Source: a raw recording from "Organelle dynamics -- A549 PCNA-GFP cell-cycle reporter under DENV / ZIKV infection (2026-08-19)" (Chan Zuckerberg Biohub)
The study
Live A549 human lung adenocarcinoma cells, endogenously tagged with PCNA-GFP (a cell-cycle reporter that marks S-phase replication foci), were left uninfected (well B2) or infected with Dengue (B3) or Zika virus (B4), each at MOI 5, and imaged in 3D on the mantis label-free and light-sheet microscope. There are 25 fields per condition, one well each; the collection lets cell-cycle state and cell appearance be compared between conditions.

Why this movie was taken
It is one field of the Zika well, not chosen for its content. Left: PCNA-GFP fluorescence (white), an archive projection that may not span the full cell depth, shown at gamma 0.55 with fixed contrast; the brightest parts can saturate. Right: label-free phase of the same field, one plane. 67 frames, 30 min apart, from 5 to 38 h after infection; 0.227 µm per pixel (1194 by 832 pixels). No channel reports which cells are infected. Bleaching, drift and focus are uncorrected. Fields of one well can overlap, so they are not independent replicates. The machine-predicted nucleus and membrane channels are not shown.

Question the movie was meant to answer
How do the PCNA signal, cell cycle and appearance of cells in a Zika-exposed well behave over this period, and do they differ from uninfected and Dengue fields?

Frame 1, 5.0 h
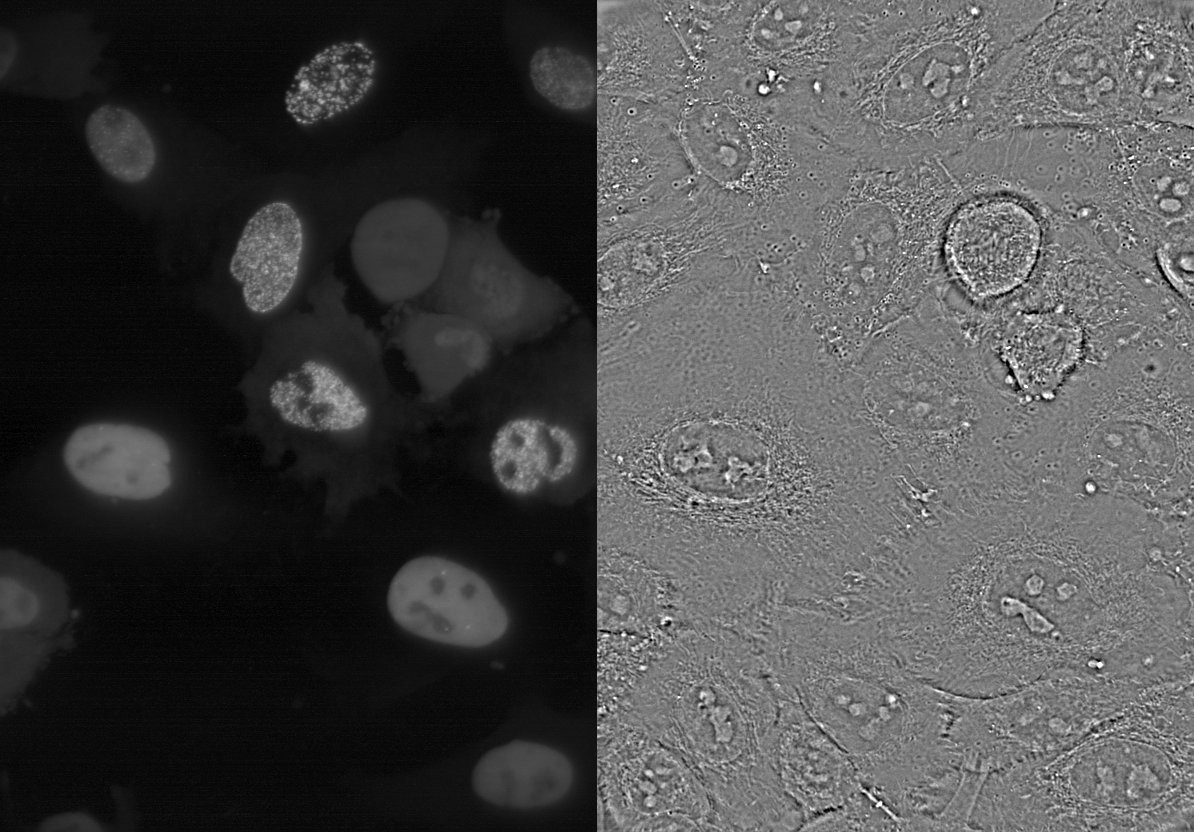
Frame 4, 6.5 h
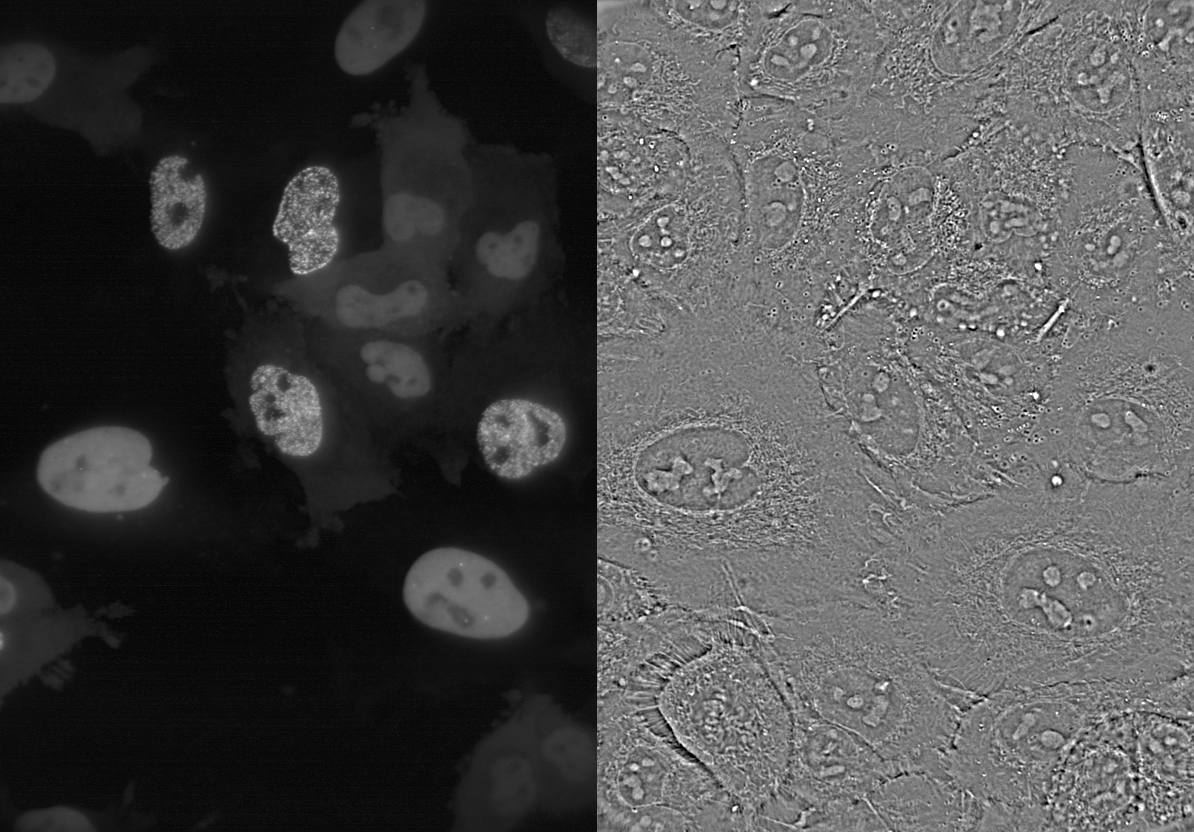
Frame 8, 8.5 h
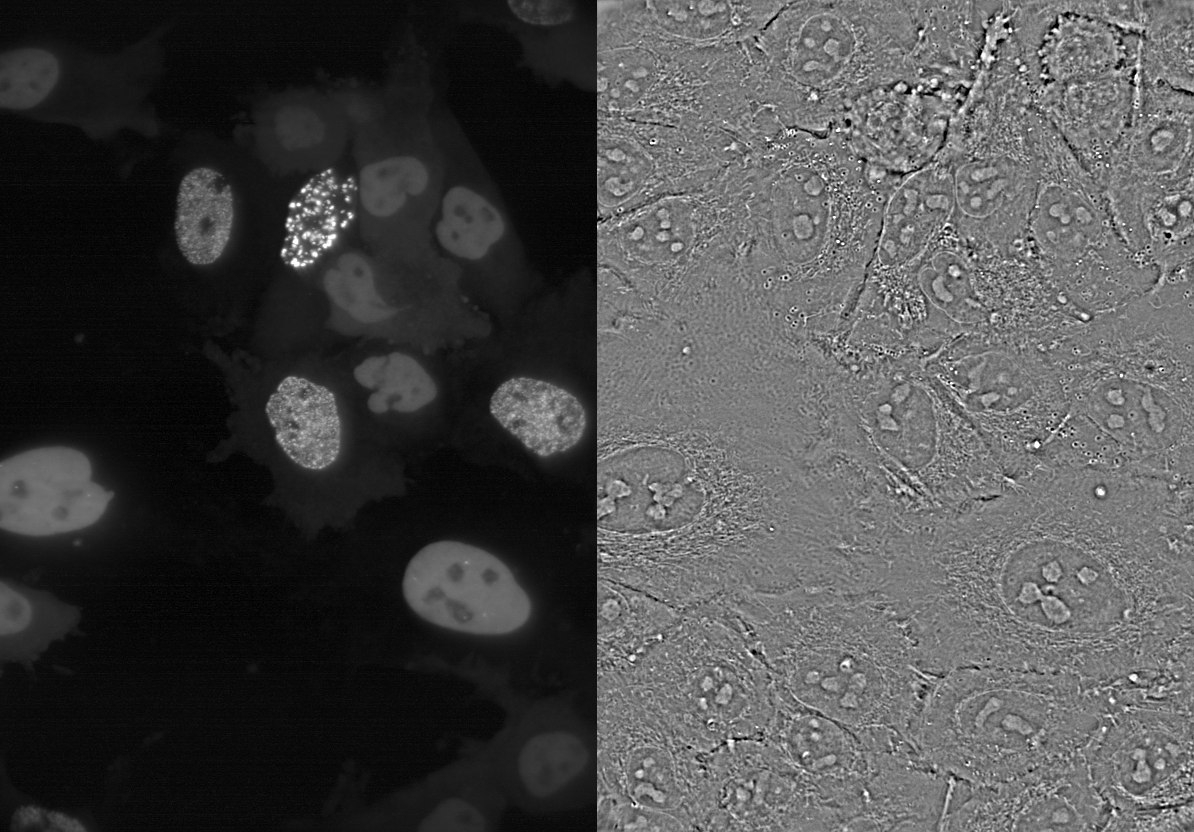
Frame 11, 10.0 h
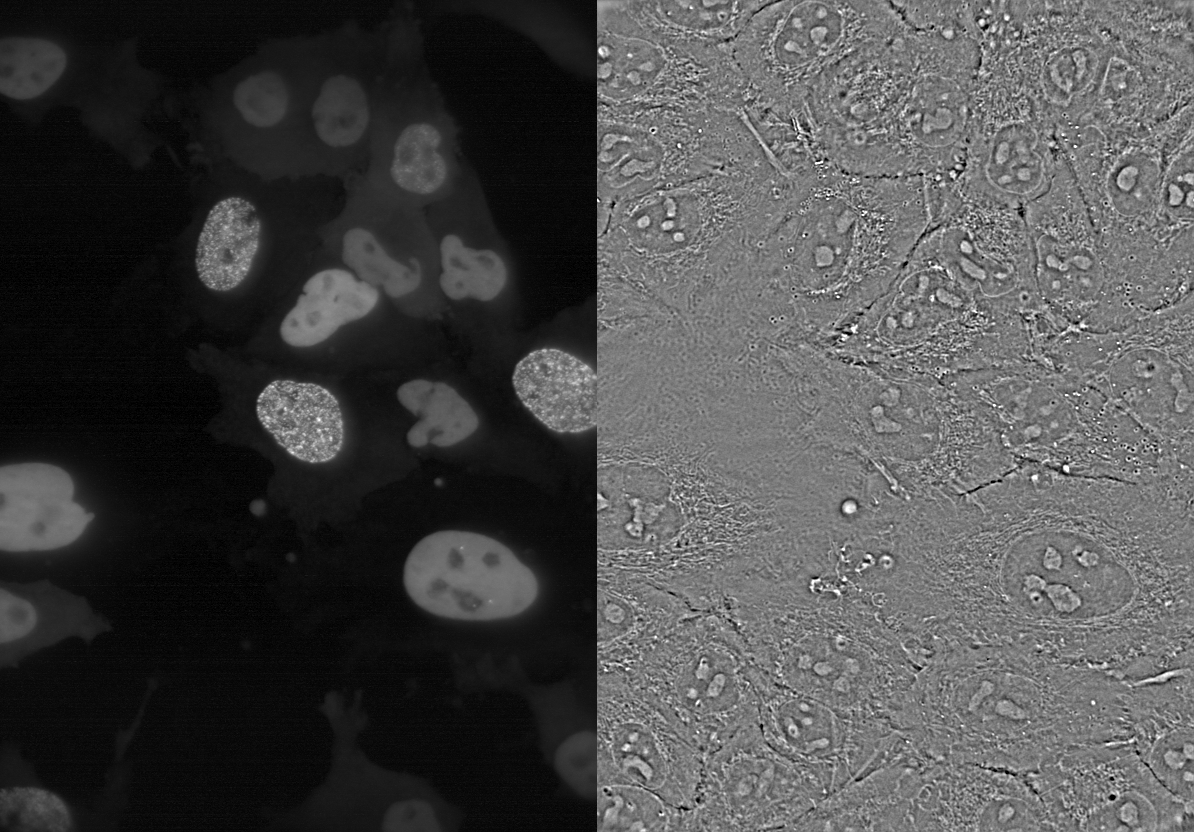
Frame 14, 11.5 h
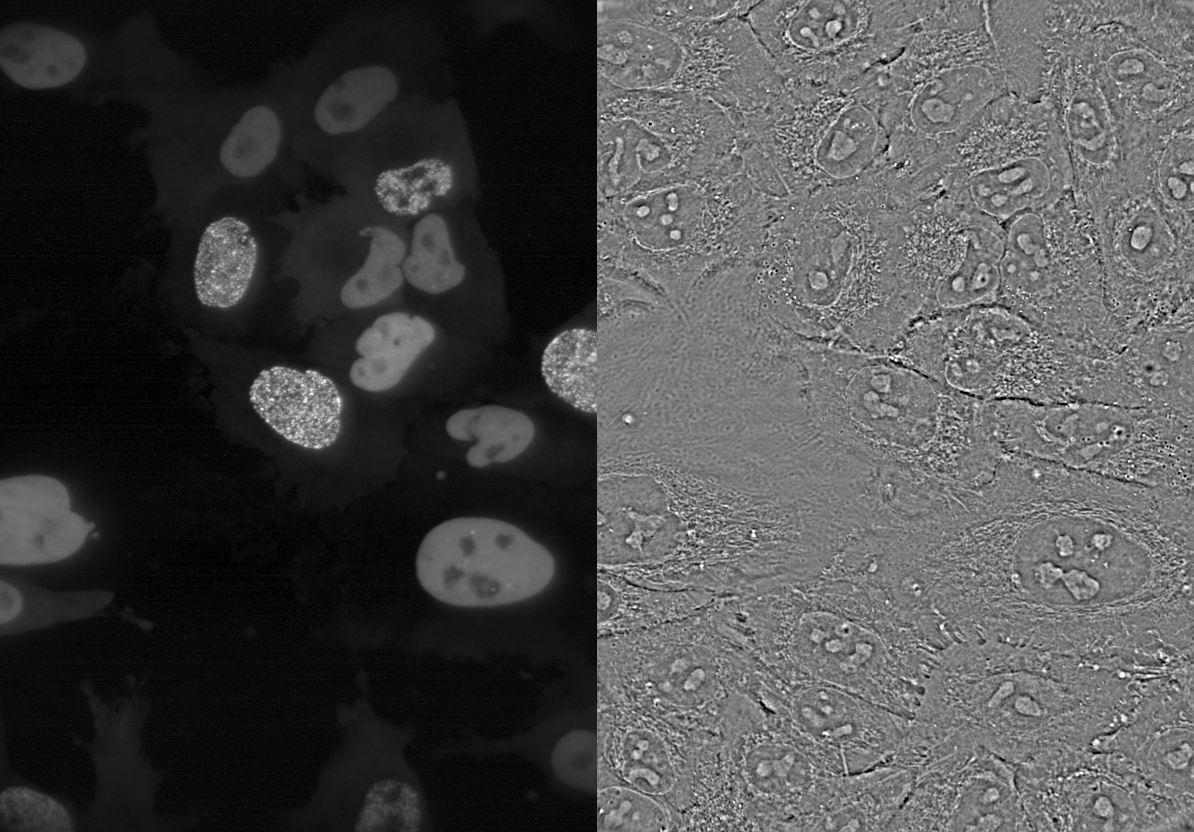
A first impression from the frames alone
The two early S-phase deaths were probably sister cells, dying within about an hour of each other. Tracing back, the curved nucleus (foci at 10.5 h, fragmented by 16.5 h) and the crescent nucleus (foci at 13.5 h, fragmented by 17.5 h) appear to be the upper and lower daughters of the cell in mitosis at 5 h. The notes treat them as unrelated. They entered S about 3 h apart yet died about 1 h apart, so time since birth or a factor inherited from the mother fits better than a fixed point in S phase. Inherited death factors or damage produce correlated sister fates in other systems. If the mother was infected before dividing, a shared viral load is another possibility. Both are inference. Shared local light dose or a death signal passing between neighbours could also explain it, and the identities rest on 30-min tracking in a crowded cluster.

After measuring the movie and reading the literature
Two sisters die first, but sisterhood explains little
In a Zika-exposed well, the first two lung cancer cells seen to die in this field were sisters that died about an hour apart, but this was one close pair of only four sister pairs that could be scored, too few to tell inheritance from coincidence.

The decisive comparison, sister against equally close and equally old non-sister death gaps, cannot be made with these movies. A re-pairing test on the four scorable pairs is inconclusive (p = 0.33, floor 0.11).

The observation itself holds for its one pair. The rounded cell at 5.0 h divides by 5.5 h; its upper daughter becomes the curved nucleus and its lower daughter the crescent. Positions move 11-13 px per step (median, maximum 27) while the young nuclei stay at least 56 px apart. PCNA texture rises at 10.0-10.5 h in one and 13.0-13.5 h in the other. They fragment at 16.5 and 17.5 h, the first deaths seen in the frames sampled. The fluorescence projection and 30-min sampling cannot create either death, since phase shows both, but they limit the gap to 0.5-1.5 h.

The meaning is open. One of four scored Zika-well pairs died close together; the others were at least 5.5 h, 4.5 h and at least 13 h apart. A cell of about the same age in the same cluster, B, entered S between the two, finished S at about 26.5 h and rounded for mitosis at 31 h. So neither age nor a fixed point in S was lethal in itself. Against coincidence, a 1 h gap has about a 9% chance, the first two deaths were sisters, and in this field the true pairing is the tightest of three. In the neighbouring field it is not.

I cannot attribute the deaths to virus from these movies alone: infection is not reported, wells are single, and one uninfected field has a probable labelled death.

One confounder was overlooked. A neighbour divided at 12.0 h, and from 13.0 h one daughter appeared to lie in a round compartment in the lower sister. When that host fragmented, the inner cell survived and spread. A projection plus one phase plane could make an overlying cell look internal, so this is inferred. It resembles mitosis-driven entosis (PMC5505699), and release of inner cells is known (PMC10907354). Whether it hastened the host's death is untested.

The nearest paper opened is PMC6039982: A549 sisters tend to die alike under a toxin. Newborn sisters die at correlated times under TRAIL (PMC4461398), and Zika kills infected A549 while mostly sparing uninfected cells (PMC5850402). What remains new is a single virus-exposed pair with S entry timed.

Verdict: sisterhood and timing confirmed; shared inheritance possible (about 30%) but not established. The archive's lineage graph across all 25 Zika fields, with an end-point infection stain, would decide it.

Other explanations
(a) Shared maternal state (inherited death-pathway proteins, damage, or viral load if the mother was infected before dividing): about 30%. For: known in other killing systems (PMC4461398; modality in A549, PMC6039982); the 9% and 1-in-17 figures. Against: 3 of 4 scored pairs apart. Untested: infection and maternal state.
(b) L's death brought on or hastened by the cell apparently inside it: about 10%. For: L carried it for about 4.5 h before dying (1 case). Against: inner-cell death predominates in mitotic entosis (PMC5505699), and U died without a tenant.
(c) A death signal between neighbours: about 5%. For: U and L were about 87 px (20 µm) apart at death by my coordinates. Against: B, the inner cell and the two cells above U survived many hours; in A549, uninfected cells in Zika cultures typically did not die (PMC5850402).
(d) Local light dose: under 5%. Against: B and other neighbours in the same light survived. The uninfected fields are weak support only, since one of the two has a probable death.
(e) Tracking swap: under 5%.

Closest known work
NEAREST: PMC6039982 (opened), A549 single-cell tracking under yessotoxin. Same cell line; sisters tend to die by the same modality (12 A/A, 11 N/N, 2 mixed at 200 nM) and sister life spans are plotted. Differs: toxin, no virus, no PCNA. Left as new: one close sister pair under Zika exposure with S entry timed, which establishes no rule.
PMC4461398 (opened for passages on sisters): time of death under TRAIL is highly correlated in newly born sisters and decorrelates within 1-2 divisions. Differs: death ligand, citing earlier work; the primary paper I tried was not in the collection.
PMC5850402 (opened): live Zika reporter in A549; translocation from about 8-9.5 h, more than half of infected cells dead within 16 h of it, uninfected cells mostly spared. No sister tracking in the passages found.
PMC5505699 (opened): mitosis-driven entosis; inner-cell death predominates, whereas here the host died.
PMC10907354 (opened): 12-18% of internalised cells are released in MCF7/MCF10A.
No print report of sister death timing under Zika was found, in a limited search.

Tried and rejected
Automatic seeded tracking: seeds misplaced and masks merged; replaced by manual centres. Phase-texture death counter: scored living cells (9 objects at 5 h where no dying cell was seen); not used. Pair scoring in Zika 0122 and Dengue 0069: cells overlap too much; adjacent same-phase nuclei in 0122 were not counted because their birth was not filmed. My earlier statement that neither uninfected field had a labelled death was wrong: on closer view one cell in B_2_0122 blebs and becomes lobed. Within-field re-pairing test: p = 0.33, inconclusive; it treats survivors as dying at 38 h and ignores distance and age. Pairs without an observed death were not scored, which biases the four towards pairs that include a death. One unblinded tracker. The archive's lineage graph was not available.

